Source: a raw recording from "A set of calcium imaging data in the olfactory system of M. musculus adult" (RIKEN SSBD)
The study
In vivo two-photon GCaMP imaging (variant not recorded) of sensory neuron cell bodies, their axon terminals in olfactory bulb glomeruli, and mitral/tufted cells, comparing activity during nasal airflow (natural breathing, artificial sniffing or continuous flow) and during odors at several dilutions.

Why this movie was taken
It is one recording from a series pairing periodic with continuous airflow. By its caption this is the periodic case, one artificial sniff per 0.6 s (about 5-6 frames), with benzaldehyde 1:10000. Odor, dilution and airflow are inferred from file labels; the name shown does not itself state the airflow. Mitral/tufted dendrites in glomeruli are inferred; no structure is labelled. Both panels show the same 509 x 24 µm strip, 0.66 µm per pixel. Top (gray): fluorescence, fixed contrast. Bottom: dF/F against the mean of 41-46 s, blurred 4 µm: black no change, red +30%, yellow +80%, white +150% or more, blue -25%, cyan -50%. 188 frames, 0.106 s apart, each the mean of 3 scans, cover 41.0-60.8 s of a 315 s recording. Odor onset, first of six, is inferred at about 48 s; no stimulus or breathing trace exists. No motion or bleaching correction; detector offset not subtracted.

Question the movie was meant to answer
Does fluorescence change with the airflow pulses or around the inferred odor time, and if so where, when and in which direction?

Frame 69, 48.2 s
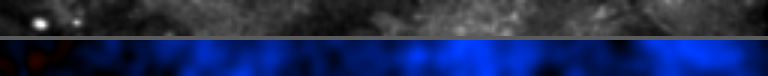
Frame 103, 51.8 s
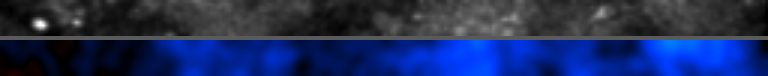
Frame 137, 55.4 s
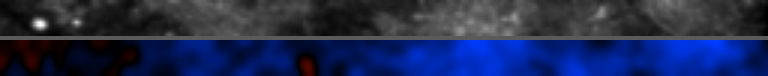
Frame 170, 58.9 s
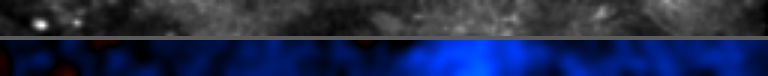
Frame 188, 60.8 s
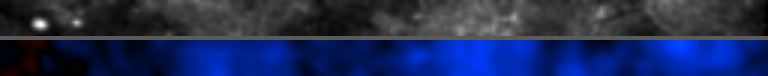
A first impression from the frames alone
The broad tuft shows a delayed second phase of enhancement, separate from its long odor response. Seen: the broad tuft stays high at 50.0 s and is still positive at 50.5 s, but is near or below average at 51.2-51.8 s. Its pulses then grow, clearly positive at 53.4, 53.9, 54.6, 55.1 and 55.6 s and above its pre-odor size at 54.6-55.6 s. Central and end peaks are at or below their pre-odor size in this interval. Because the long odor response ended first, lingering odor alone explains this poorly. Inference: release from lateral inhibition, post-inhibitory rebound, short-term facilitation of sniff input, or a slow gain cycle unrelated to odor (the tuft was also fairly strong near 43.8 s and weak near 47.8 s).

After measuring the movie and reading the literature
Late bump in one tuft after odor
About six seconds after an odor reached a mouse's nose, three airflow pulses in one broad patch of smell-relay dendrites were larger than all 13 before the odor, but this was seen after one odor presentation and may be ordinary slow wandering of that patch's activity.

The deciding test, repeating the measurement over all six presentations, could not be run: only 20 s around the first was supplied. The only other movie gave 0 of 1 clear repeats.

What is seen: all four tufts respond to the inferred odor. The broad tuft stays high longest, 43% up at 50.0 s, when the central and end tufts are near or below baseline, and reaches baseline by about 52 s. Then three consecutive pulses, at 54.6-55.8 s, peak at 35-39%, above all 13 pre-odor pulses (maximum 29%). A fit insensitive to sniff-phase sampling agrees: sniff amplitude 28.0 against 18.5-24.2 before odor, mean 11.7 against at most 5.1. The other three tufts show no rise. The growth is uneven and the end abrupt: the next pulse is 3%.

Could processing produce it? Averaging three scans per frame and the uneven sampling of the sniff do not; gamma, offset, saturation and in-plane motion do not. Choice of baseline matters to the percentages. The 20 s excerpt and selection of the event make it look more exceptional than it may be. Axial movement was not measured.

Strength: p is 0.007-0.045 from eleven baseline cycles, uncorrected for four tufts or for selection. A bump is not favoured by AICc.

The continuous-airflow movie cuts both ways. Its slow trace agrees with this one after odor (detrended r 0.75) but not before, which favours odor-locking. Yet its rise (7.6%) barely exceeds one before odor (6.7%), p 0.16-0.23. Thus the tuft wanders without sniff pulses or odor, but neither movie has a pre-odor wave as large as 11.6%. The reader's refuting condition is therefore not met.

Three readings remain. I favour ongoing tuft-specific fluctuation (45%), despite that size mismatch. Next is a long tail uncovered as shared suppression lifts (27%): relative to central and end tufts, the broad tuft is nearly on a plateau, 14-19% from 51.6 to 55.2 s. Against it are the abrupt end and the larger sniff amplitude. A genuine odor-triggered second phase gets 17%. Cause and mechanism are untested; nothing separates rebound, facilitation and centrifugal drive, and the claim covers one tuft after one presentation.

The nearest paper opened, PMC8059884, already shows prolonged, facilitating and biphasic glomerular dynamics. OFF responses (PMC3578271) and asynchronous mitral bursting (PMC4254087) are also known, though PMC3578271 saw no spontaneous glomerular transients apart from deep breaths. Only a separate rise at 5.5-7 s in one tuft would be new. The source paper was not available.

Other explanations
(a) Sum of two ordinary after-effects: a slow positive tail in the broad tuft plus post-odor suppression shared across tufts that partly lifts by 54-55 s; about 27%. For: central and end sit at -13 and -18% at 51-52 s and recover to -7 by 54.6 s; broad minus their mean is 14-19% from 51.6 to 55.2 s, then 6-11% at 56-57 s, so the separate second phase nearly vanishes. Against: finer smoothing shows dips near 52.2 and 54.0 s; the end is abrupt while the others stay suppressed; sniff amplitude itself rises to 28.0, which an added tail does not give; it assumes the broad tuft shares the suppression.
(b) A genuine odor-triggered second phase (release from inhibition, rebound, or facilitation); about 17%. For: size and locality; similar timing in the continuous movie. Against: 0 of 1 clear repeats; facilitation of sniff input does not by itself explain a rise without sniff pulses; rebound normally follows inhibition promptly (general knowledge), and the broad tuft was barely suppressed.
(c) Renewed or residual odor; about 4%. Against: the small tuft, which matched the broad one at the first odor sniff (+167 vs +164%), stays slightly below average (cycle means -1, -5, -2). A tuft uniquely sensitive to traces is not excluded.
(d) Motion, focus, saturation, display scaling or bleaching; about 3%. Against: checks. Axial motion was not measured.
Other: about 4%.

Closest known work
Nearest: PMC8059884 (passages opened), glutamate imaging onto mouse M/T dendrites. Same: glomerulus-specific slow dynamics, including prolonged increases returning slowly after odor, slow facilitating rises and biphasic responses. Differs: glutamate input, and the passages read show no late second rise seconds after odor. What would be left as new is only a separate rise 5.5-7 s after onset in one tuft, if it repeats.
PMC3578271 (passages opened): juxtaglomerular OFF responses whose latency follows stimulus duration. Differs: individual interneurons, at offset. It reports no spontaneous neuropil transients except with deep breaths, which counts against my leading reading, though with a different dye and preparation.
PMC4254087 (passages opened): rat mitral cells burst spontaneously, asynchronously even between neighbours. Differs: bursts last >100 s; spikes.
PMC3610170 (passages opened): M/T GCaMP2; fluctuations and apparent offset responses largely follow sniffing, and glomeruli vary together across trials. Differs: here airflow is imposed and the event is in one tuft.
PMC8127944 (passages opened): counts 1 s after the plume because inhibition can produce rebound in tufted cells. Differs: much earlier.
PMC3778317 (abstract only): basal forebrain stimulation raises M/T activity for 2-35 s; not tested here.

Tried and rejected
In-plane motion, brightness, saturation, duplicate frames and offset, sniff-phase sampling, gamma and half-strip effects: none explains it. Tail versus tail plus bump: bump not favoured by AICc in either movie, which counts against a second phase. Known-SD surrogates: replaced. Between-movie correlation: not decisive. Renewed odor: disfavoured by the small tuft. Corrections to my first draft: it counted 11 pre-odor pulses, there are 13; it gave a continuous-movie frame as about 27%, it is 25.4%; it called that movie's spontaneous waves comparable in size, but they are smaller on the 1.8 s measure. Ten searches found no report of such a late phase.

